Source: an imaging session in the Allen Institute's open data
# VIP cells in a patch of visual cortex favour one picture in eight

VIP interneurons are usually described as carrying news about the animal: that it is running, aroused or rewarded. In this mouse's primary visual cortex, what mattered most during the task was which photograph was on the screen. Seven familiar pictures kept the local VIP cells nearly silent. The eighth let them fire in shared bursts for as long as it kept returning, whether the mouse ran or sat. It was the favourite of 28 of the 32 cells, yet they showed no clear preference for it on its first flash.

In the neighbouring area, VIP cells were active under more of the pictures, depended much more on the animal's state during the task, and were most active under the pictures whose arrival the mouse tended to miss.

## The cells and the experiment

VIP cells, named for vasoactive intestinal peptide, are inhibitory neurons that mainly inhibit other inhibitory neurons. Their chief targets are somatostatin cells, which restrain the dendrites of pyramidal neurons and inhibit VIP cells in return. Active VIP cells are therefore thought to raise the gain of the cortex around them. That wiring is known from other work; only VIP cells were recorded here.

An adult male mouse watched a photograph flash for a quarter of a second every 0.75 s, with grey in between. After a block of repeats, typically lasting about 14 s, the picture changed, and a prompt lick earned water. Licking early postponed the change. The mouse knew the eight images from 47 earlier sessions. It caught 136 of 171 changes (80%), with a median reaction time of 0.36 s, and also licked at 16% of ordinary repeats. On 178 occasions a flash was omitted. Grey screens preceded and followed the hour of work, and a short film ended the session.

Two-photon calcium imaging followed 32 VIP cells in primary visual cortex (V1), 75 and 150 µm deep, and 52 in the lateromedial area (LM), 75 to 274 µm deep. Twelve further candidates were copies leaking between imaging depths or lacked a usable signal, and are left out. Activity is given as ΔF/F, the fractional rise in fluorescence over baseline, averaged across cells. The value for a flash includes the gap after it.

The mouse supplied a useful comparison of its own. It ran for the first 21 minutes, averaging 25 cm/s, and sat almost still for the last 37. Its hit rate barely moved: 78% running and 80% sitting.

## 1. The V1 cells share a single favourite

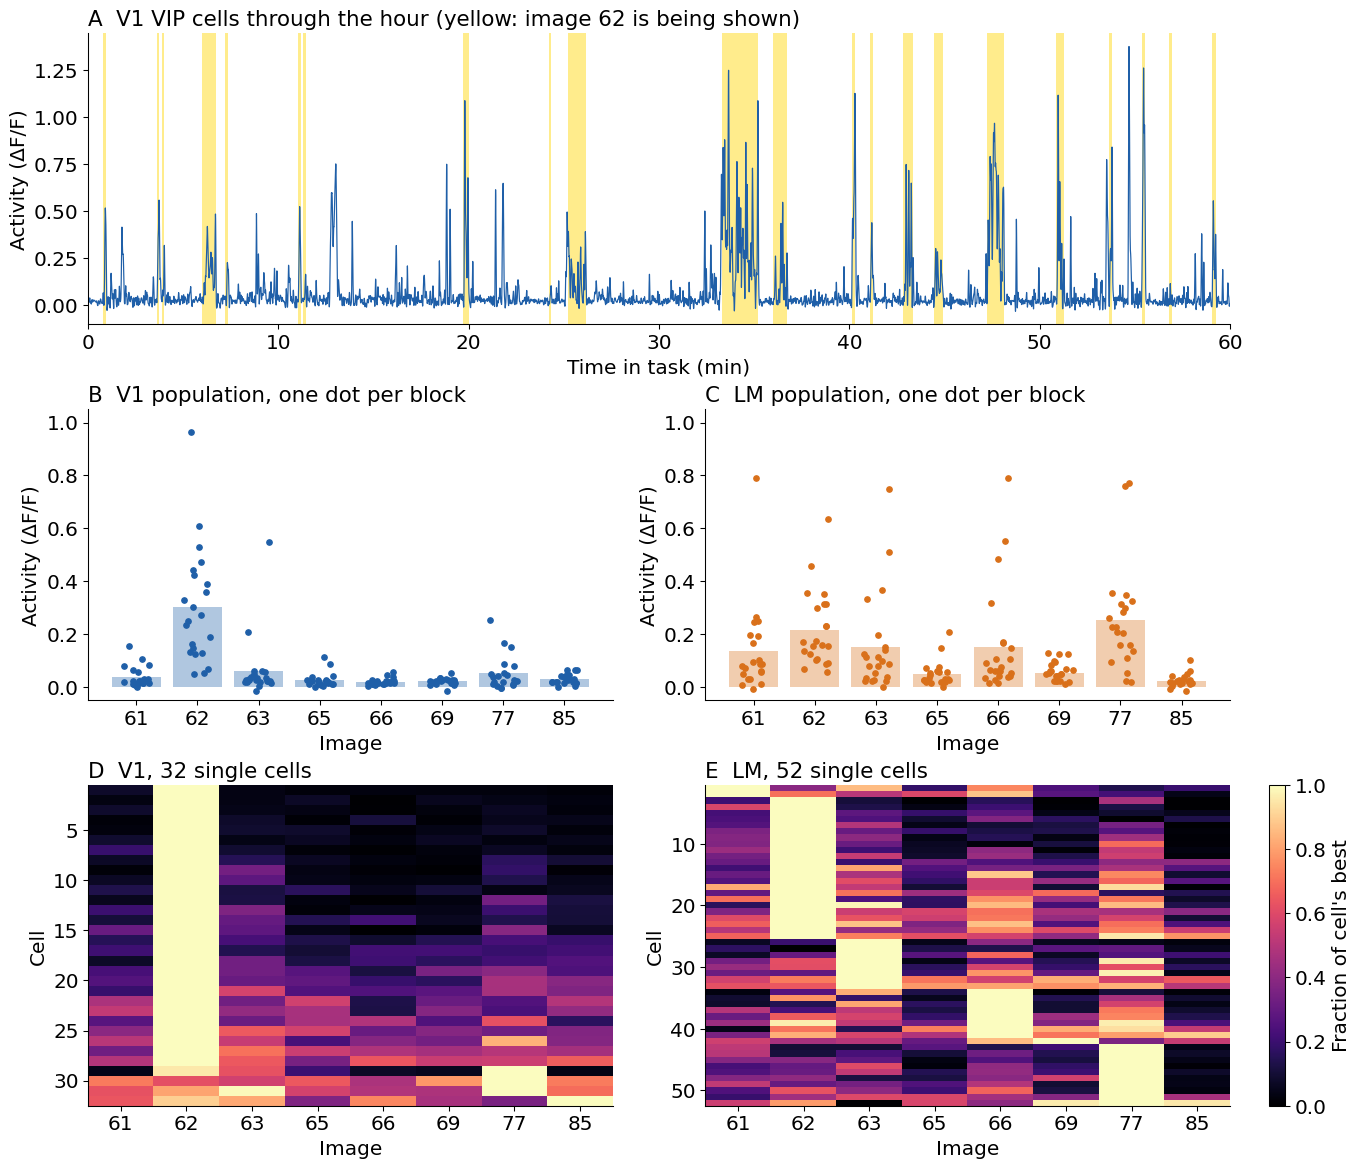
Once a block was under way, from its fifth flash on, V1 activity averaged 0.30 under image 62 and between 0.02 and 0.06 under each of the others (panels A and B). The contrast is about eightfold, or fourfold if a lower resting level is taken as baseline. Image 62 made up 15% of these flashes but 76% of those on which the population exceeded 0.5. It was the best image for 18 of 20 cells at 75 µm and 10 of 12 at 150 µm. With picture labels shuffled among blocks, typically 12 of the 32 cells shared a favourite by chance, against the observed 28 (p < 0.001).

The preference held while the mouse was motionless and not licking. It was not light from the screen, because it persisted late in the grey gaps. The surrounding tissue shared the preference, but its fractional brightening was a tenth of that in the cell bodies. Picture identity predicted 21% of the flash-to-flash variance of V1 activity in held-out blocks. Running, licking, reward timing, eyelid opening, brain motion and elapsed time together predicted none.

Why should so many cells agree? In other work, low-contrast gratings drive VIP cells, whereas high-contrast gratings drive somatostatin cells and suppress many VIP cells (Millman and colleagues, 2020). Cells in one small patch of V1 all view about the same part of the screen. My guess is that image 62 is faint or smooth at that spot and fails to recruit the inhibition that the other seven do. If so, another patch would favour another picture. The photographs were not available to check this.

## 2. Bursts are shared mainly within an area

LM told the pictures apart too, with 35 of 52 cells significantly selective, compared with 22 of 32 in V1. Its profile was broader (panels C and E above). Image 77 averaged 0.26, although it did little in V1. Image 62 was about level with it at 0.22 and was the favourite of the most cells, 23. Three pictures gave about 0.15, and three gave 0.06 or less. The LM cells agreed best about what silenced them: image 85 was the worst for 30 of the 52.

Even a favoured picture only made activity possible. Under image 62, the V1 population was at baseline on the quietest tenth of flashes and above 0.78 on the busiest tenth. Such fluctuations were shared across depth more than across areas. With picture and behaviour accounted for, the two V1 depths rose and fell together with a correlation of 0.78, and the two upper LM depths with 0.66. LM pairings that included the few deeper cells were weaker, 0.18 to 0.56. Pairings of a V1 depth with an LM depth reached only 0.13 to 0.41. Individual cells were far more loosely tied, with pairs averaging 0.17 within V1 and 0.07 between areas.

A single brain-wide arousal signal would not produce this pattern alone. VIP cells are reported to recruit one another, partly through acetylcholine (Karnani and colleagues, 2016, as discussed by Granger and colleagues, 2020). That could turn a small local release from inhibition into a group burst, although common input from nearby pyramidal cells would look the same.

## 3. The preference arrives a flash late

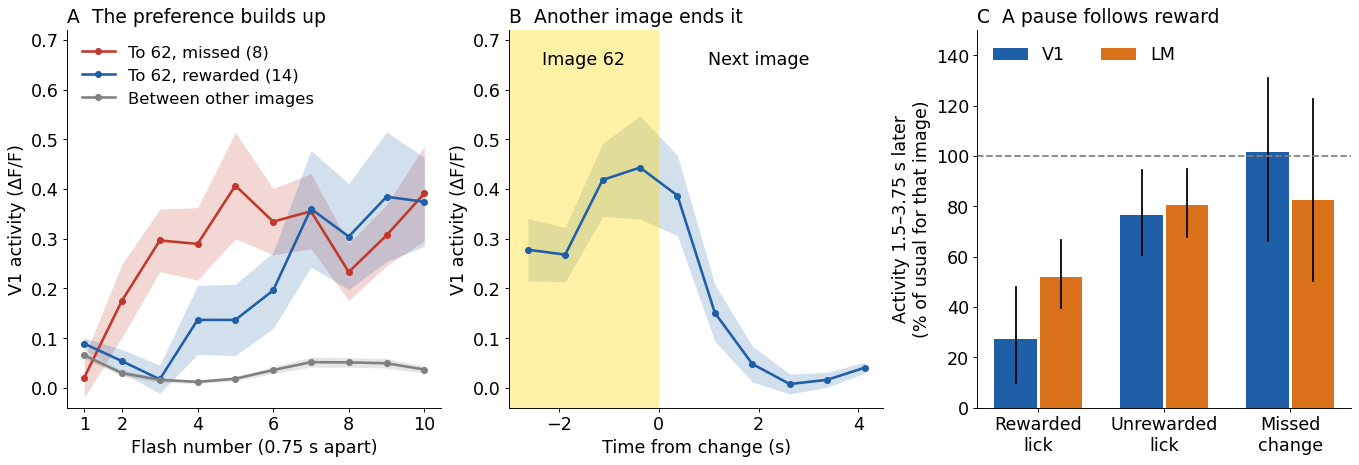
Sensory responses usually peak at first sight and then adapt. This one grew. On the first flash of image 62, V1 activity was 0.06, the same as after changes between other pictures. By the seventh flash it was 0.36.

Most of the delay came with the reward that usually follows a change. The eight occasions on which the mouse missed the change to image 62 show the build-up without it: 0.02 on the first flash, 0.18 on the second and 0.30 on the third (panel A; shading shows standard errors). Fluorescence lags behind firing, and calcium events inferred from the traces rose sooner, to about 30% of their eventual level on the first flash and 85% on the second. The cells themselves therefore seem to need about a second.

Once established, the activity did not wear out, and it lasted through a block of nearly two minutes. A different picture ended it, taking it from 0.44 to 0.05 by the third flash (panel B). This also happened on the three occasions when the mouse missed that change. Inferred events fell by more than half within the first flash, so much of the tail is the slow decay of the calcium signal.

One plausible mechanism for the late start is that inhibition left by the previous picture takes about a second to fade. Another is that image 62 recruits some inhibition when fresh and loses it through adaptation. Either way, any disinhibition it permits arrives mostly after the mouse has decided whether to lick.

## 4. Reward is followed by a pause

When the change to image 62 was rewarded, the fluorescence took about 4.5 s to build up instead of 1.5 s. Over the second to fourth flashes, activity was 0.07 after reward and 0.25 after a miss (p = 0.02). The eventual level was the same.

The pause was general. Between 1.5 and 3.75 s after a rewarded change, V1 activity stood at 27% of its usual level for the picture being shown, and LM activity at 52% (panel C; lines show 95% intervals). After unrewarded licks both areas stayed near 80%. After missed changes V1 was at about 100% and LM at about 80%. Relative to just before a rewarded change, 35 of the 84 cells fell significantly and five rose. The cells were also harder to excite. An omitted flash within 3 s of reward raised LM activity by 0.05 instead of 0.37, and V1 activity by 0.08 instead of 0.23.

A running mouse slows sharply to drink, which may explain much of the effect in LM. During the sitting period, LM was no lower after hits than after misses (62% and 65%). V1 still dropped to 35% after hits.

This contrasts with the cortex-wide activation of VIP cells by reward seen while mice first learn an auditory task (Szadai and colleagues, 2022). Here the water was well predicted and the animal long trained. I suspect that drinking interrupts a state of watching for the next change, and that this state supplies the cells' drive. Water itself cannot be separated from the long bout of licking that goes with it.

## 5. When the mouse sits down, LM loses most of its omission response

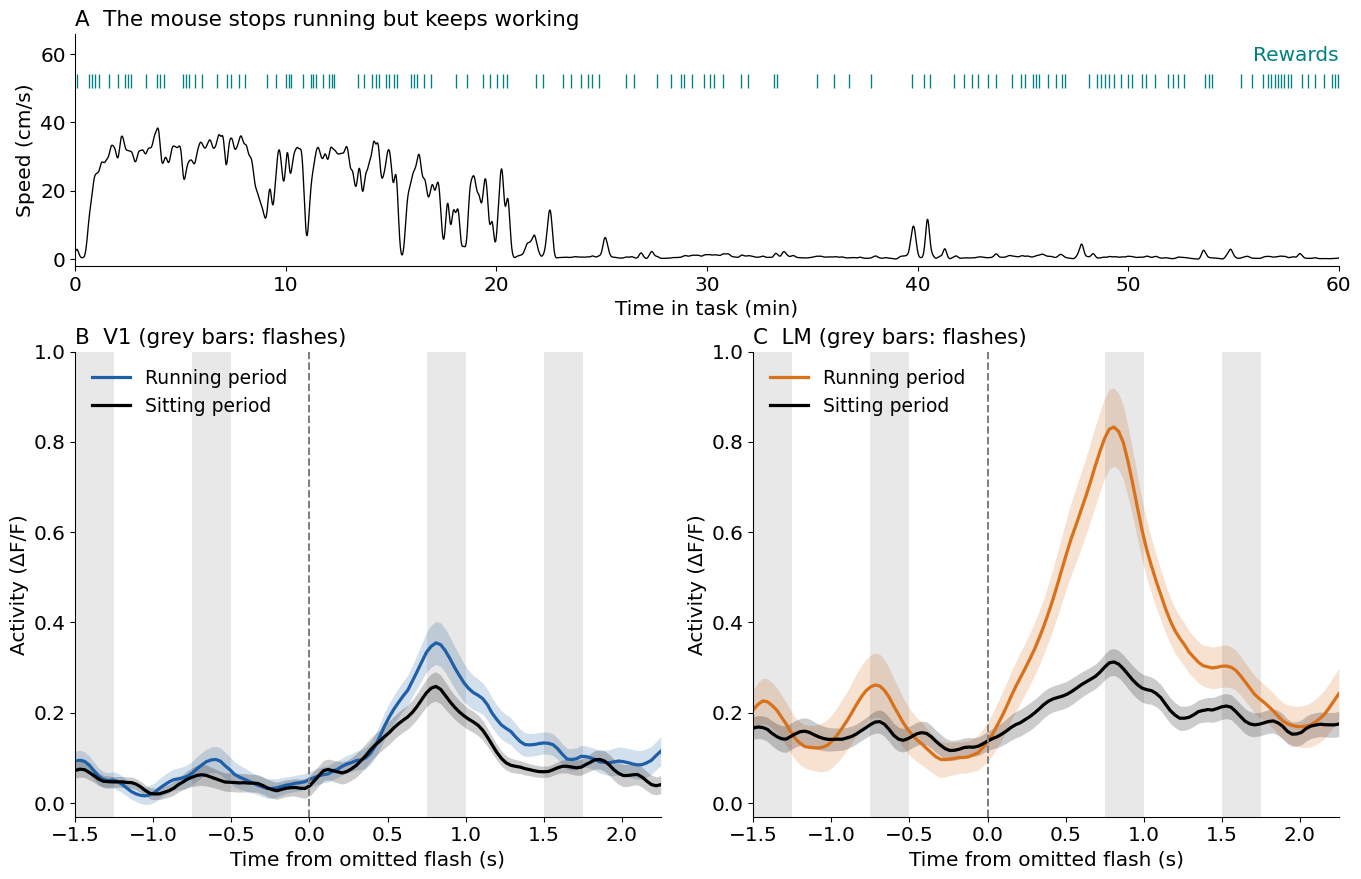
The standard behaviour of VIP cells under familiar images (Garrett and colleagues, 2020) was present. Activity climbed in the gap before each flash in 53 of the 84 cells. When a flash was omitted, 66 cells climbed further, and the population peaked at 0.8 s, just as the next picture arrived to cut it off.

The two areas parted when the running stopped. In LM the rise during an omission fell from 0.63 to 0.16, and it was smaller in 44 of 52 cells. The loss lay mainly at 75 and 150 µm; the few deeper cells changed little. In V1, at those same two depths, the rise fell only from 0.26 to 0.18. LM's response had been growing through the running period and collapsed within minutes of its end, which does not look like gradual fatigue. The focus drifted during the session, but the 20 LM cells that grew brighter showed the same loss, from 0.40 to 0.13. The loss also remained for omissions with no recent licking.

Running is known to excite VIP cells (Pakan and colleagues, 2016), and the omission response probably exposes that background drive whenever the picture's suppression lifts. Here LM leaned on it more than V1 did. The eyelids also narrowed when the mouse sat, and the switch happened only once, so locomotion, arousal and gaze remain entangled. Three quarters of the LM response vanished with no fall in hit rate, although the sitting mouse was less discriminating: its licks at ordinary repeats rose from 11% to 19%.

## 6. V1 keeps its preference while LM's shifts

The V1 response to image 62 was 0.27 during running and 0.32 during sitting. Among selective V1 cells, 17 of 22 kept their favourite across the two periods. The median correlation between a cell's early and late picture profiles was 0.88, close to the 0.92 obtained by dividing the blocks at random.

In LM only 11 of 35 selective cells kept their favourite, and the median correlation was 0.39. Much of that is noise, since random divisions gave only about 16 cells and 0.65, but the shift exceeded their usual range of 0.47 to 0.77. It also had a pattern. Activity under image 61 fell from 0.21 to 0.07 and under image 63 from 0.23 to 0.09, while images 62 and 77 lost nothing.

LM cells may thus be active for two reasons. Some pictures suppress them only briefly, letting a running-related drive through in the gaps, and others support activity in either state. This is a guess, and time alone may contribute, since the two halves of the sitting period agreed at only 0.47. If right, it would mean that an LM cell's apparent preference depends on what the animal is doing.

## 7. LM is most active under the pictures the mouse tends to miss

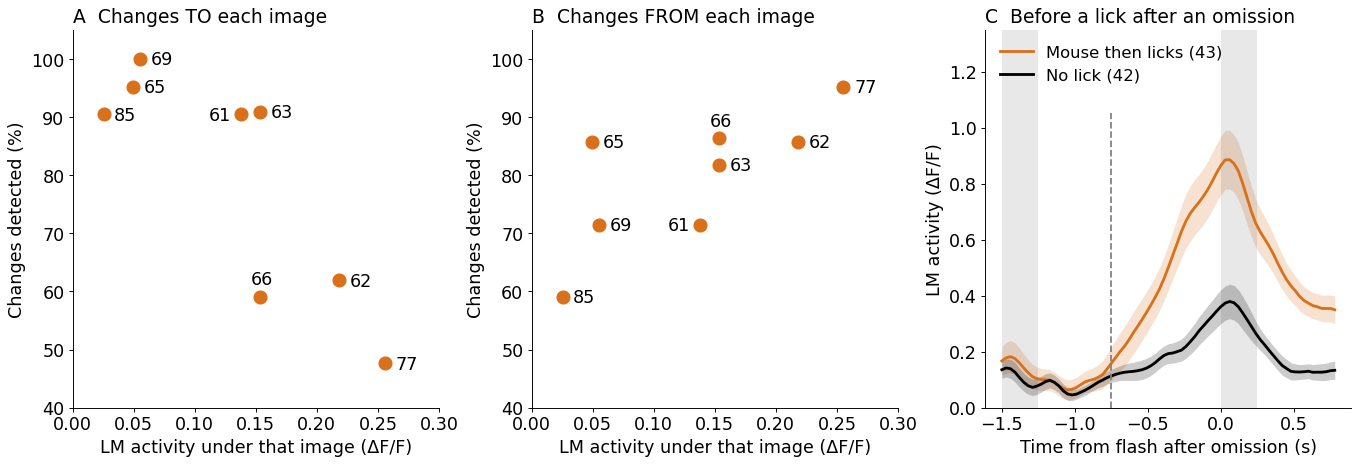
The mouse's errors were uneven. It caught every change to image 69 but only 10 of 21 changes to image 77. The more activity a picture allowed in LM, the less often its arrival was detected (r = −0.84, p = 0.015) and the more often its departure was (r = 0.74, p = 0.035). These are largely two views of one asymmetry. Changes towards a picture that left LM quieter were caught 93% of the time (78 of 84). Changes in the other direction were caught 67% of the time (58 of 87).

The asymmetry held in both running and sitting. It was not produced by the pause after reward, because rewarded blocks alone gave nearly the same relation (r = −0.81). V1's profile did not predict detection (r = −0.38, p = 0.34). With only eight pictures, and a relation noticed after the fact, this is suggestive.

The simplest reading needs no causal role for VIP cells. A strong picture may both suppress them and grab attention, so that the mouse licks most readily when visual drive steps upward. LM's larger receptive fields would sample that overall strength better than one patch of V1.

Moment-to-moment activity said little about the next action. For a given picture, state and waiting time, activity just before a repeat did not distinguish 248 mistaken licks from correct waiting. Such a comparison scores 0.5 at chance and 1 if perfect; V1 scored 0.50 and LM 0.49. Weighting individual cells added little. Hits were not reliably foretold either, once the outgoing picture was known.

Omissions were a possible exception. The mouse almost never licked during the gap itself, but licked at 52% of the flashes that followed one. LM climbed higher before those licks (panel C, which pools running and sitting; the dashed line marks the omission). Within each period, larger-than-median climbs were followed by a lick 63% of the time and smaller ones 38% (score 0.72, p = 0.002). Raised gain might make the returning picture look new.

Two things argue for caution. The score stayed near 0.7 within a single picture, but fell to about 0.6, no longer significant, in the few comparisons also closely matched for waiting time. And during running, LM was somewhat more active just before changes than before repeats (score 0.64), although the mouse should not have been able to foresee them. I found no timing error to explain this, so modest predictive effects here deserve limited trust.

## 8. The task holds the cells far below their capacity

When the flashes ended and the screen stayed grey, both populations rose within about two seconds. Over the next half minute, with the mouse still sitting, V1 averaged 0.65 and LM 0.73, and 75 of the 84 cells were above their level late in the task. V1's average includes one large five-second burst; without it the level was 0.43, still somewhat above that under its favourite picture. This fits the idea that image 62 spares the cells more than it excites them.

On grey, both areas were more active when the mouse ran. It set off 36 s after the last flash, with nothing changed on the screen, and for half a minute V1 averaged 1.04 and LM 1.21. Two minutes later, with the mouse sitting again, activity was about a third of that or less. Before the task, too, the cells were active while the mouse ran (0.13 in V1 and 0.45 in LM) and fell nearly silent when it stopped to sit and lick (0.02 and 0.05). Grey alone was therefore not enough.

Nor was running. The mouse set off again as the closing film began. Across the first three 30-second showings, V1 activity fell from 0.70 to 0.15 to 0.02, and LM activity from 1.19 to 0.37 to 0.20, even as the mouse sped up from 41 to nearly 60 cm/s. Each of these transitions happened once. They suggest that the cells are driven hardest just after a change, whether in the scene or in the animal's own behaviour, and then settle.

## What this suggests about the circuit

These results come from one session in one mouse, with one patch of each area, so the contrast between V1 and LM could be a contrast between two locations in the visual field. Pupil size could not be measured, which leaves arousal only partly controlled.

Within those limits, VIP activity looks like the outcome of two influences. A broad drive rises with running, and perhaps with surprise, and lapses while the mouse drinks. A local, picture-dependent suppression decides where that drive is expressed. If the known wiring applies, and image 62 is indeed faint at this spot, the result would be a map of disinhibition that settles in a second or so and raises cortical gain wherever the current scene gives the least input. Recording somatostatin cells alongside VIP cells, while moving image 62 across the screen, would test that idea directly.

